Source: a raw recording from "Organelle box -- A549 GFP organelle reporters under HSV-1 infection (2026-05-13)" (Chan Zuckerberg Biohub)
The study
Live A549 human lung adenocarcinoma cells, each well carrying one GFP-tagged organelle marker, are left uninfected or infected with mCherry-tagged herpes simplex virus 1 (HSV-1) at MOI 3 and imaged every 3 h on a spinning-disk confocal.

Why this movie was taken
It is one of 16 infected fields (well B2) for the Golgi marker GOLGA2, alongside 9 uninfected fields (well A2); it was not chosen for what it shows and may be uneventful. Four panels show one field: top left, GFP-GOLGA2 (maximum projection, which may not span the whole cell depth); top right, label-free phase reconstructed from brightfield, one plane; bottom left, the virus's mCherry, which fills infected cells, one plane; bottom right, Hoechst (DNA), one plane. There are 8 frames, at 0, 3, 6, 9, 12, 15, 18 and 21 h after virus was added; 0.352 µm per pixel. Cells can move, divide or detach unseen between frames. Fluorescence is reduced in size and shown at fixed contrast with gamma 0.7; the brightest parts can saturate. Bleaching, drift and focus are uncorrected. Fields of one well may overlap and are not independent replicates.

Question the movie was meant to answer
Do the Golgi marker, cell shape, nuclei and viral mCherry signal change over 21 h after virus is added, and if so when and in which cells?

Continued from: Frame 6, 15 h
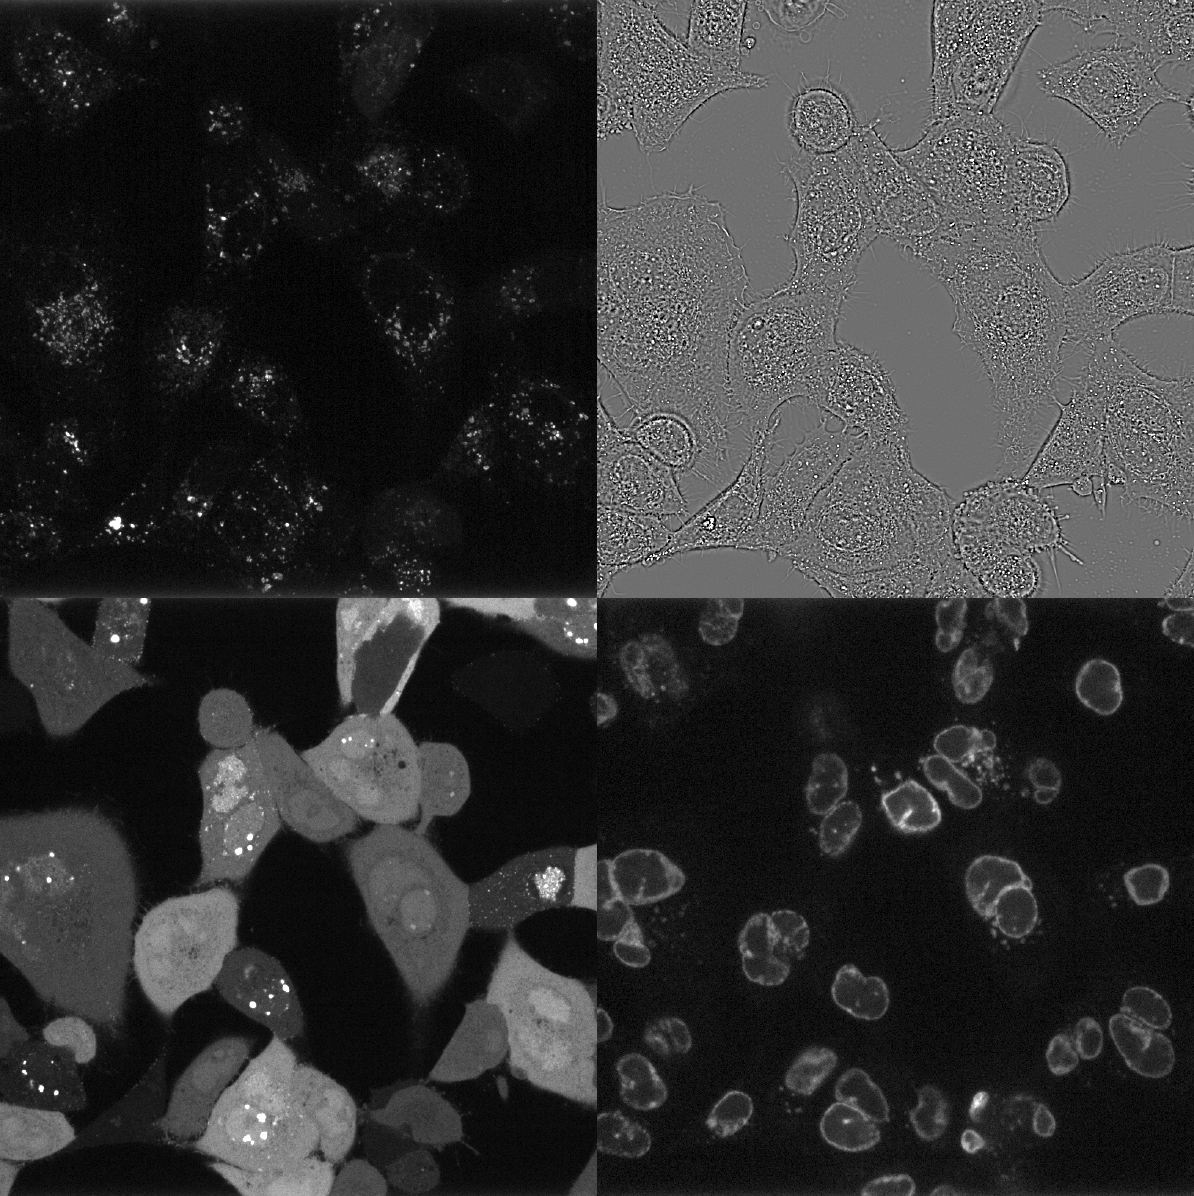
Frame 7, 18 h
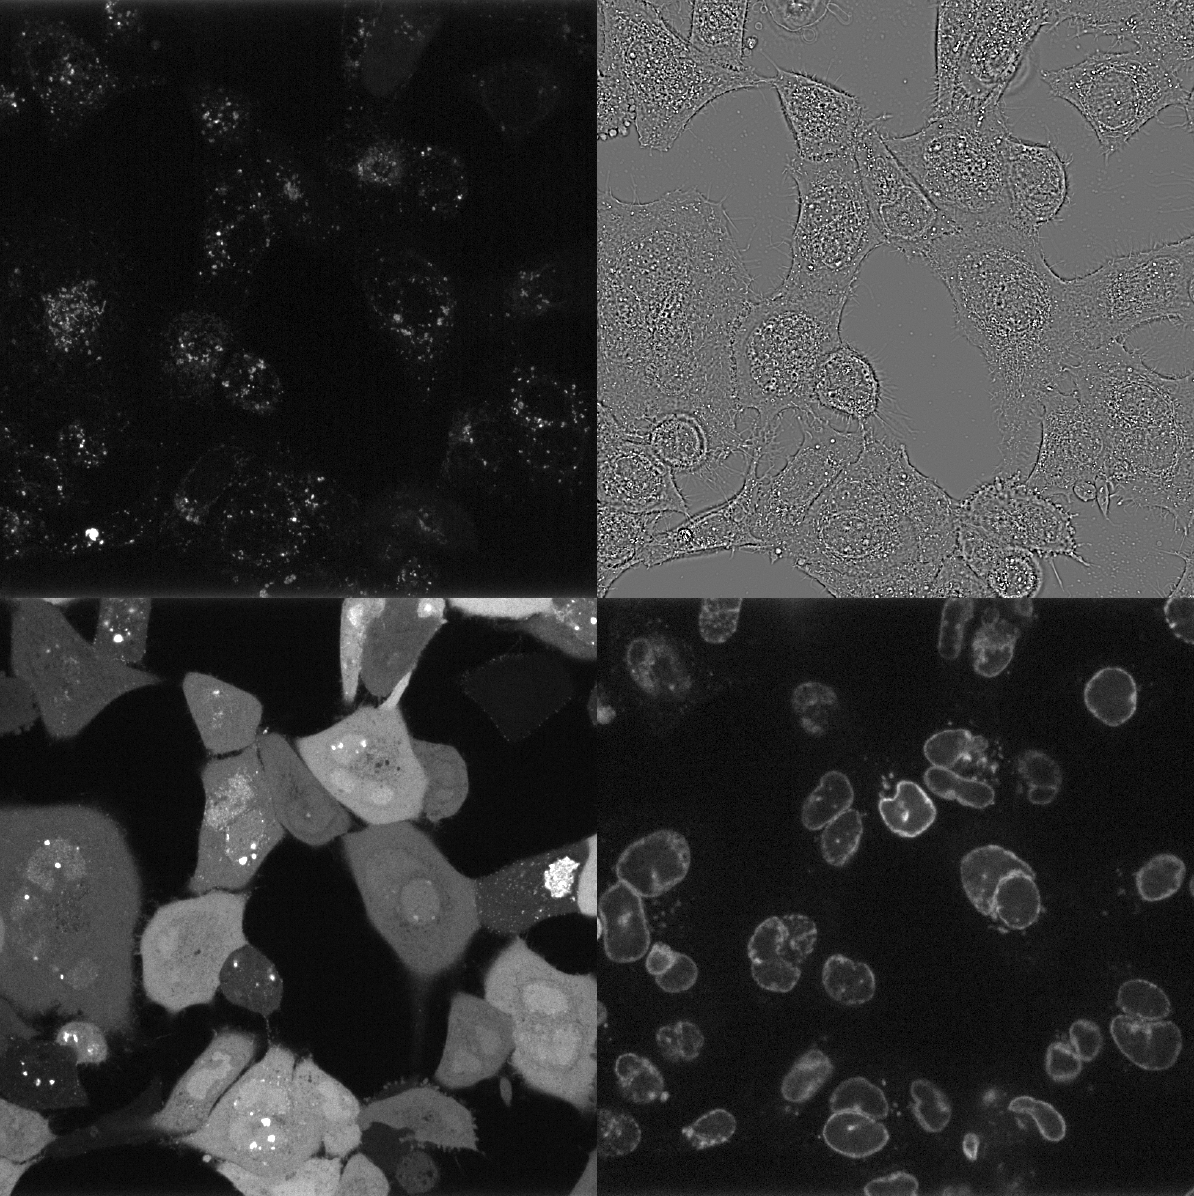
Infection is maturing inside cells that still hold together. The elongated cell near the bottom edge gains strongly in mCherry, with a sharply bright area over its nucleus, and the bright multinucleate cell also rises steeply. The sharpest local gain is in a granular cluster over the nucleus of the dim-bodied cell at the right edge, which could be viral assemblies or aggregated reporter. Nuclear enrichment is clearer in the giant cell and the binucleate cell at the right edge. This fits enlarging replication compartments, though the focal plane contributes. In the two-nucleus cell that first showed intense nuclear domains, those domains now look more diffuse, so the reporter's distribution may be shifting.

Rounding remains reversible: the round cell at the upper left has flattened into a polygon despite more mCherry and new puncta. Conversely, a dim, puncta-bearing cell has contracted to a ball on a thin retraction fibre. The shrunken cell beside the giant cell stays round but retains mCherry, so it has not obviously lysed.

The enclosed dim cell at the top edge stays sharply dimmer than its surrounding arms, arguing against free cytoplasmic mixing between them. The nearly negative cell, with its smooth nucleus, brightens slightly but stays far dimmer than its neighbours. GOLGA2 stays fragmented, with no ribbon recovery.

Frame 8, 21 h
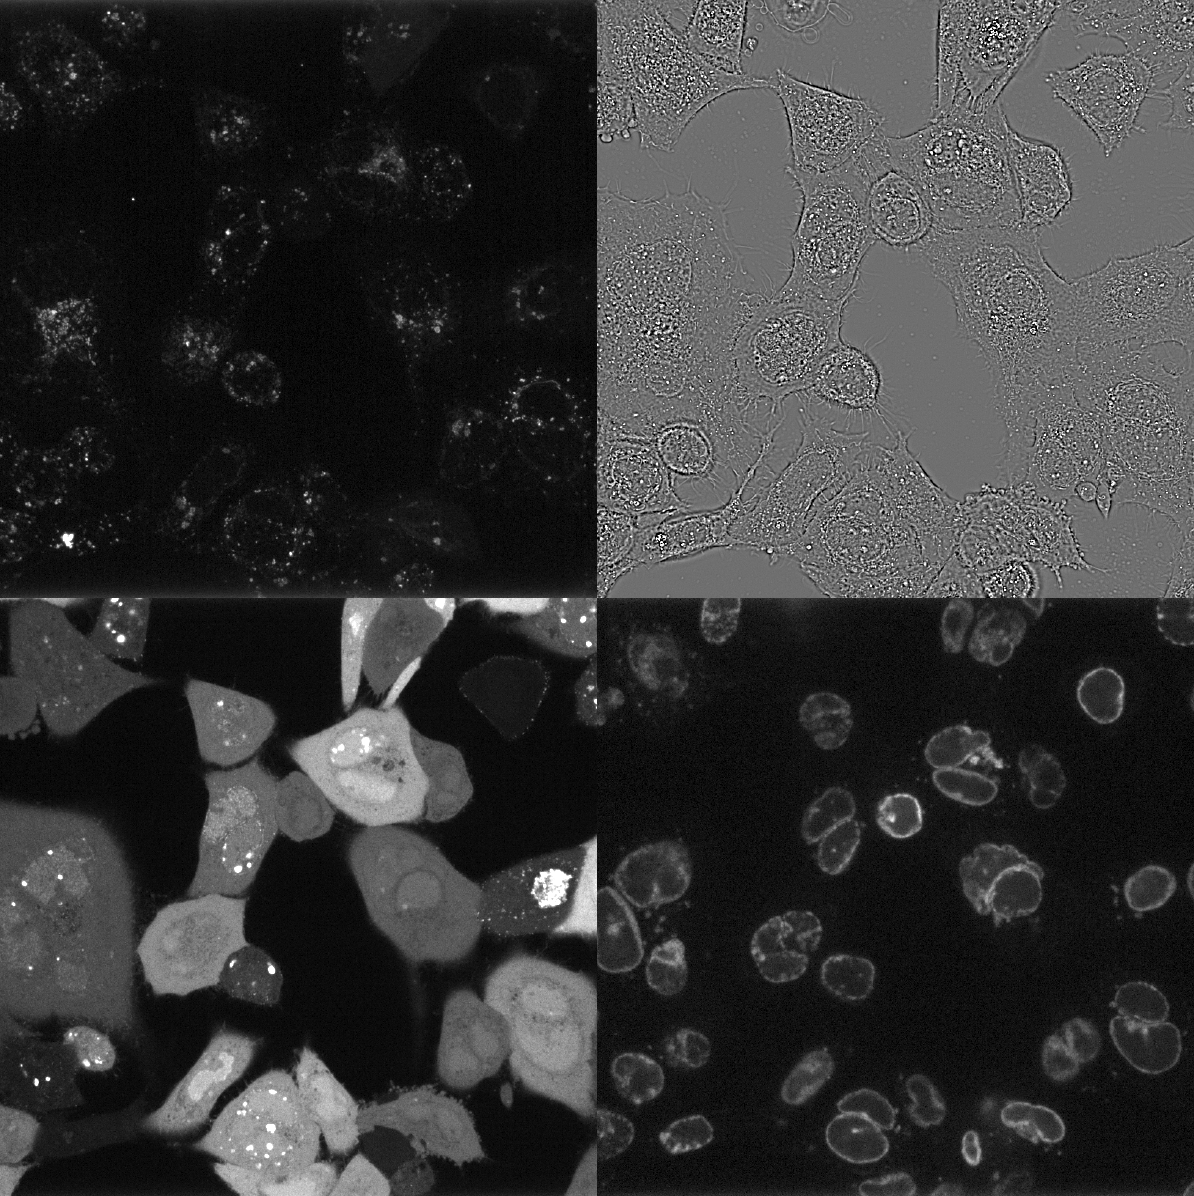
Reporter accumulation is levelling off in several cells that lit up first, while late cells are still filling. mCherry is nearly steady in the bright cell beside the giant cell and in the spread cell with scattered Golgi, but rises by roughly a fifth or more in the bright binucleate cell and in the elongated cell near the bottom edge. In that binucleate cell, mCherry more fully fills the lower nucleus, whose Hoechst outline has become a smoother oval, while large puncta persist over the upper one. This fits expanding replication compartments, although focus may contribute. The large cell near the bottom edge has gained many puncta.

The spindle-shaped cell beside the bright binucleate cell has rounded up, its nucleus has become smaller and rounder, and its GOLGA2 cluster has faded to a haze. Its intact Hoechst rim argues against mitosis; virus-induced rounding is more likely, though earlier reversals mean death cannot be assumed.

GOLGA2 fragments now ring the nucleus in the contracted puncta-bearing cell but stay clustered in the giant and bright binucleate cells; no clear ribbon returns.

The nearly negative cell has contracted slightly but keeps a smooth nucleus. The mCherry specks along its edge are clearer, possibly virus particles or debris on its surface. Its diffuse interior signal, still rising slowly, is better evidence of weak viral expression than the specks.

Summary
HSV-1 replicates in the nucleus and uses Golgi-derived membranes for glycoprotein processing and envelopment, so both compartments can be remodelled during infection. At 0–3 h the A549 cells formed a nearly confluent sheet, mostly with compact GOLGA2-positive Golgi, and one cell completed mitosis. By 6 h some cells expressed mCherry, and Hoechst had shifted toward nuclear rims around dark spaces, as replication compartments are known to marginalise chromatin [PMC5378911]. The sheet retracted, from about 92% cover at 3 h to 70% at 9 h, then recovered only to about 80% by 18–21 h. mCherry rose sharply and spread to more cells from 9 to 15 h. Golgi ribbons and clusters broke up mainly between 6 and 12 h, with no clear recovery. By 18–21 h mCherry was enriched over many nuclei and puncta had accumulated; early cells levelled off while late cells still brightened. A few cells contracted or rounded, though most stayed attached. Some positive cells may have fused, but overlap and prior multinucleation leave this unproven.

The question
Yes, all four features change, and three uninfected fields from well A2 do not show these changes, though one well of each condition is limited replication. mCherry appears in several cells at 6 h, becomes widespread at 9–12 h, and rises mainly in late cells by 15 h; uninfected cells stay dark. Nuclei with Hoechst-poor centres rise from none at 0 h to 7 of 40 at 6 h and about half from 12 h, against at most two per uninfected field. Cells retract at 6–9 h, partly respread from 12 h, and individually round later; uninfected sheets keep filling in. The typical size of GOLGA2-positive objects falls from about 25 µm² at 6 h to 10 at 9 h and 5 at 12 h, then stays low, while uninfected Golgi stay near 23–33 µm². Fragmentation does not track mCherry brightness cell by cell: the brightest cell at 6 h still had a central cluster. The brightest GOLGA2 signal falls about 64%, against 4–26% in uninfected fields, so bleaching alone is unlikely to explain it, but dispersal and loss of marker cannot be separated.

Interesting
1. The nearly mCherry-negative cell's nucleus changes from fairly even Hoechst at 6 h to a rim with a dark interior by 9–12 h, as in strongly positive cells and rarely in uninfected ones. Its faint diffuse mCherry also climbs slowly from 12 h. It is probably infected with little reporter expression; high confidence in the change, moderate in its cause. ICP4 and ICP8 staining would test this.

2. Retraction at 6–9 h affects dim and bright cells alike, then partly reverses while mCherry rises. Two other infected fields retract too, and three uninfected fields do not, so a response to infection or to the inoculum is more likely than general imaging stress. Confidence is high in partial reversal, moderate in the link to virus addition. Compare mock and UV-inactivated virus, imaging more often.

3. Some cells hold intense mCherry puncta in a dim cytoplasm, whereas others fill diffusely; the right-edge cell's granular cluster over its nucleus brightens from 12 to 21 h. Viral assemblies, lysosomal reporter or aggregates are possible. Confidence is high in the pattern, low in identity. Z-stacks with capsid and LAMP1 staining would distinguish them.

